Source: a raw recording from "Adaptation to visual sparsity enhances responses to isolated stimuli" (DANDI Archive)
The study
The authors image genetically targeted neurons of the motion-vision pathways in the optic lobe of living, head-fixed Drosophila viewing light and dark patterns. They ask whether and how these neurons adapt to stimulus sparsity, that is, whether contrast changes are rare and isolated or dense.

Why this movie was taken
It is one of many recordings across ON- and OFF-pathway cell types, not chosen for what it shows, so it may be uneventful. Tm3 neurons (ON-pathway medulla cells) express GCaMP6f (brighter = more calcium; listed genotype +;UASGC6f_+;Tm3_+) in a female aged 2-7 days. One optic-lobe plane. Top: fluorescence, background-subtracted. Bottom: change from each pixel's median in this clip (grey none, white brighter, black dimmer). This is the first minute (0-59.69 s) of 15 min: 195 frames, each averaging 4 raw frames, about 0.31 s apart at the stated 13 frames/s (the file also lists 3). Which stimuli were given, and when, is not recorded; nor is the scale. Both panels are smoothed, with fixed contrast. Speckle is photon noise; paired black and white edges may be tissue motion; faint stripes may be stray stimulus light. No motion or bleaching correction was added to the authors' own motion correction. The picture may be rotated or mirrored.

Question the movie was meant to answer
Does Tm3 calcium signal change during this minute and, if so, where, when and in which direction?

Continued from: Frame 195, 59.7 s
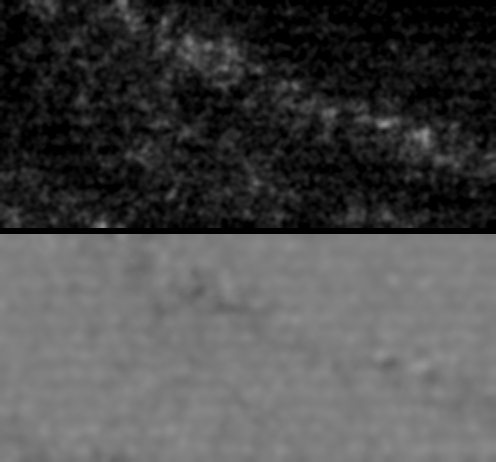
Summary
Tm3 neurons relay brightening from the lamina to deeper ON-pathway circuits, each column sampling a small patch of visual space. In other work, L1 releases less inhibitory glutamate when light increases and GABAergic inhibition also contributes (PMC6845231), so Tm3 depolarizes and calcium enters, which GCaMP6f reports here. From about 13 s on, calcium changed mainly in brief waves, roughly 6 s apart, that crossed the columns in about 0.5 to 0.75 s. Waves from the far stretch to the stretch beside the slanted neurites came near 13, 25.7, 37.5 and 50 s. Waves the other way came near 32, 44.5 and 56.3 s, and less clearly at 20 s. This is expected if bright edges crossed the visual field in opposite directions in turn. Smaller groups fired alone, as at 22.5, 27.4, 52.3 and 53.5 s. Before 10 s, responses were strong at 0.3-0.6 and 7.4 s, but the tissue moved and a different depth came into focus at about 4.3 s, so the band-wide brightening there is only partly calcium. Between waves, as at 28.3-31.4 and 33.8-36.9 s, calcium lay on a flat floor slightly below median, probably rest.

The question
Yes, Tm3 calcium changes, almost always upward, in the band, the parallel row and connecting neurites. The 37.2 s frame shows the far stretch active alone, and 31.7 s the first stretch active alone. Decreases are small; the compact dips of the first 4 s are mostly focus. Similar waves recurred after about 24.3 s. Of four such pairs, three were about 20-30% smaller in peak the second time and one was not, while the far columns at 56.6 s matched or exceeded 32.3 s. Bleaching, position, coarse sampling or a changed stimulus could cause that, so a lasting loss is not shown and adaptation cannot be judged. All times assume 13 frames/s.

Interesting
1. The order of activation reverses from wave to wave. Fixed differences in response delay between columns could not do this, so light moving across the visual field is the likeliest cause. I am confident of the order, fairly confident of the cause. Another fly's Tm3 recording in this dataset also shows sweeps in both directions. Logged edges and full-field flashes would settle it.

2. The activity pattern recurs at about 24.3 s, and within each direction larger and smaller waves alternate. This suggests a repeating four-part stimulus with two strengths or patterns. I am moderately confident, as one minute holds under two repeats after 13 s. Comparing matched waves over the full 15 min, with stimulus logs, would test both this and adaptation.

3. Band, parallel row and neurites often load calcium together, notably at 31.7 s, and the active part of both rows moves outward together by 32.3 s. Depolarization may spread through whole columns, supplying several layers. I am moderately confident, since different cells could overlap. Sparse single-cell labelling, with layers identified, would test it.

